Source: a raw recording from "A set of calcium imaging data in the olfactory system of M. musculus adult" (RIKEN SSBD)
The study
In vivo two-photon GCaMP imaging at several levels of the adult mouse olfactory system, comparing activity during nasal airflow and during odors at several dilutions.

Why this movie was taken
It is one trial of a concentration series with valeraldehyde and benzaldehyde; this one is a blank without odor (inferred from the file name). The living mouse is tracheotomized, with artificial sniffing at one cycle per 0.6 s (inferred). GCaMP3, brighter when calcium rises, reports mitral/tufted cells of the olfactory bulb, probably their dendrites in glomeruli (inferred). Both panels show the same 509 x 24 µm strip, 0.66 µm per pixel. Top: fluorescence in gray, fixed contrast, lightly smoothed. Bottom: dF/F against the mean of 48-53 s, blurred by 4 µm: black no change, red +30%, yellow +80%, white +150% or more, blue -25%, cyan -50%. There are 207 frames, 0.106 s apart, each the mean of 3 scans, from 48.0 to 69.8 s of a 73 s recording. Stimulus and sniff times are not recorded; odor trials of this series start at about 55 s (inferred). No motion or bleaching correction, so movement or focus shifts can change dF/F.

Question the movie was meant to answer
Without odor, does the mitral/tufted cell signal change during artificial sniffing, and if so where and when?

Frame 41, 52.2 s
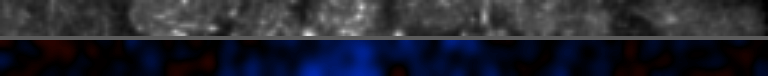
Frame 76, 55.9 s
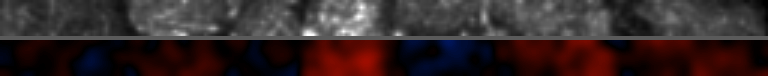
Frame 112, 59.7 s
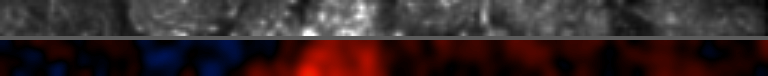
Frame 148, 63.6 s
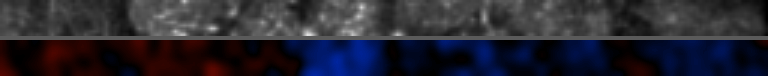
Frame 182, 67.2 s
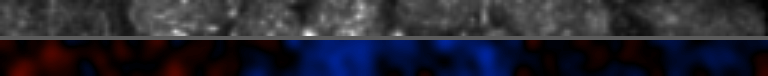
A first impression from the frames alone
Selective response of about 6 s inside the stimulus window of a presumed blank. The frames show the middle glomerulus rising from about 55.4 s, peaking 27% above its mean at 56.7 s, holding to about 61.4 s and falling within about two beats. This spans roughly ten beats. The far domains join, but the larger glomerulus and nearest far-side neighbor do not rise comparably. In earlier notes, odor responses in the other four trials of this field start at 55.0-55.4 s. Abrupt start and stop suggest a gated input. Inference: a flow or pressure step, a solvent or tubing smell, or intrinsic drive. Carry-over of the test odors is less likely because glomeruli that answered those odors barely change. A blank subtracted as zero would then bias dose curves.

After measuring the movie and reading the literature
Smell-free trial still switches some glomeruli on
In one mouse trial labelled as having no odor, three of seven measured smell-processing areas brightened at about the time odor begins in other trials, one of them for about six seconds, so the "blank" may not have been an empty stimulus; what caused it is untested.

Missing tests come first: there is one blank, no valve or flow log and no flow-only or solvent-only trial, so the cause is untested.

The strip crosses seven measured domains of mitral/tufted dendrites that, apart from C, clearly follow each artificial sniff at 1.67 Hz. In this presumed blank, 3 of 7 leave their steady state together, with steepest rises at 55.4-55.6 s. The middle glomerulus M climbs to about 20% in two or three sniffs, holds until 61.2 s and is back by about 62.5 s. E follows at about half that height. F peaks near 20% but fades within 3 s. These plateaus lie well outside all five baselines: M 0.194 against at most 0.038, E 0.109 against 0.026, early F 0.142 against 0.015. A and C are too weak to count; B and D do not step.

Each frame averages three scans and is lightly smoothed, which can blur edges by about a tenth of a second but cannot make a six-second plateau. dF/F against 48-53 s could turn drift into a step, but the top-panel fluorescence shows the same rise, reversibly, in both halves and all row bands of M, whether or not the display gamma is undone. The narrow strip could hide axial movement; in-plane shift is at most 0.1 pixel.

Timing suggests an input gated on the odor schedule. In 4 of 4 odor movies, activity changes mostly at 55.1-55.6 s and again at 61.0-62.3 s. The onset match rests on three domains. The end match rests firmly only on M; E is at its baseline limit and F has already faded. M's edges also barely exceed its largest baseline edge, so I put gating at about 80%.

What was gated is open. A general flow increase should strengthen sniff-locking widely, but B and D do not gain. Selective pressure sensitivity remains possible: in the nearest paper opened, PMC6768483, clean-air and vacuum changes affect some mouse glomeruli and not others; 12 of 45 rat mitral cells respond to deodorized airflow (PMC3027679). A solvent, tubing or trace smell fits at least as well. Carry-over of the test odors is less likely: C and D, driven to about +130 to +200% by benzaldehyde 1:900, barely change, and M is suppressed in 4 of 4 odor trials. Against that, E and F are excited by some of these odors, the blank map best resembles sustained benzaldehyde 1:900 (r = 0.51), and non-monotonic dose curves are common (PMC11908152).

The rise was not found inside odor trials; an apparent one was spill-over. Biased dose curves are therefore a caution, not a result. The source text could not be read. What remains new is one unreplicated mitral/tufted example of a known kind.

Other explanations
1. Carry-over of benzaldehyde or valeraldehyde, about 15% (inside the 45%). Against: in C and D, which reach about +130 to +200% at Bz 1:900, C shows at most an uncertain +12% and D none; M is suppressed in 4 of 4 odor trials. For: E is excited by both benzaldehyde doses and F by Va 1:100; the best match of the blank map to a sustained odor map is Bz 1:900 (r = 0.51); M's suppression shrinks from -15% (Bz 1:300) to -6% (Bz 1:900), and non-monotonic doses are known (PMC11908152). A very low dose is not excluded.
2. Spontaneous or brain-state drive, about 17%. For: n = 1; only M has a firm late edge; baselines are short. Against: three domains start together at the odor time, and plateaus lie far outside the baselines.
3. Motion, focus or bleaching, about 3%. Against: shift at most 0.1 px, no step in D beside M, reversible. Axial movement was not measured directly.
4. Mislabelled trial, about 5% (inside chemical): the label is inferred from the file name; the response is weaker than and unlike the four opened odor trials.

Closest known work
Nearest: PMC6768483 (passages read). In mouse lateral bulb, clean-air and vacuum changes alter sensory-axon signals in a ventral glomerulus while a dorsal one is unchanged. Same: selective, stimulus-gated response without odor. Differs: breathing mice, input axons, lateral bulb, controlled flow. Left as new: only a single M/T example during artificial sniffing, in a glomerulus that the tested odors suppress.
PMC3027679 (passages read): rats with artificial nasal flow of deodorized air; 12 of 45 mitral cells are air-sensitive, and flow rate alters spontaneous patterns. Differs: electrophysiology, deliberate flow change.
PMC6597857 (passages read): artificial inhalation of clean air drives 22 of 231 superficial tufted and 0 of 89 mitral cells; notes incomplete odor clearance. Differs: no gated blank.
PMC13116878 (passages read): glomerulus-specific basal activity set partly by airflow and slightly by ambient odor. Differs: awake, basal maps.
PMC11908152 (passages read): non-monotonic M/T dose responses; supports keeping the trace-odor rival.
PMC8691435 (passages read): clean-air code in honey bee glomeruli. Differs: insect.
PMC7378796 (passages read): sniff-locking; cites Iwata 2017.

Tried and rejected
M's apparent early rise in the benzaldehyde trials (+11 and +14%) looked like the blank response; by columns it is a gradient from bright neighbour D, with M's left half already below baseline. A global sniff-gain increase: not in B or D. A sniff-clock change: M's phase moves 6 degrees and frequency is about 1.67 Hz in all five trials. A match of the blank map to odor maps: early r about -0.2; sustained -0.07 to 0.51. Treating A and C as responders: withdrawn after the five-baseline null. Treating E and F as marking the end of the window: withdrawn.

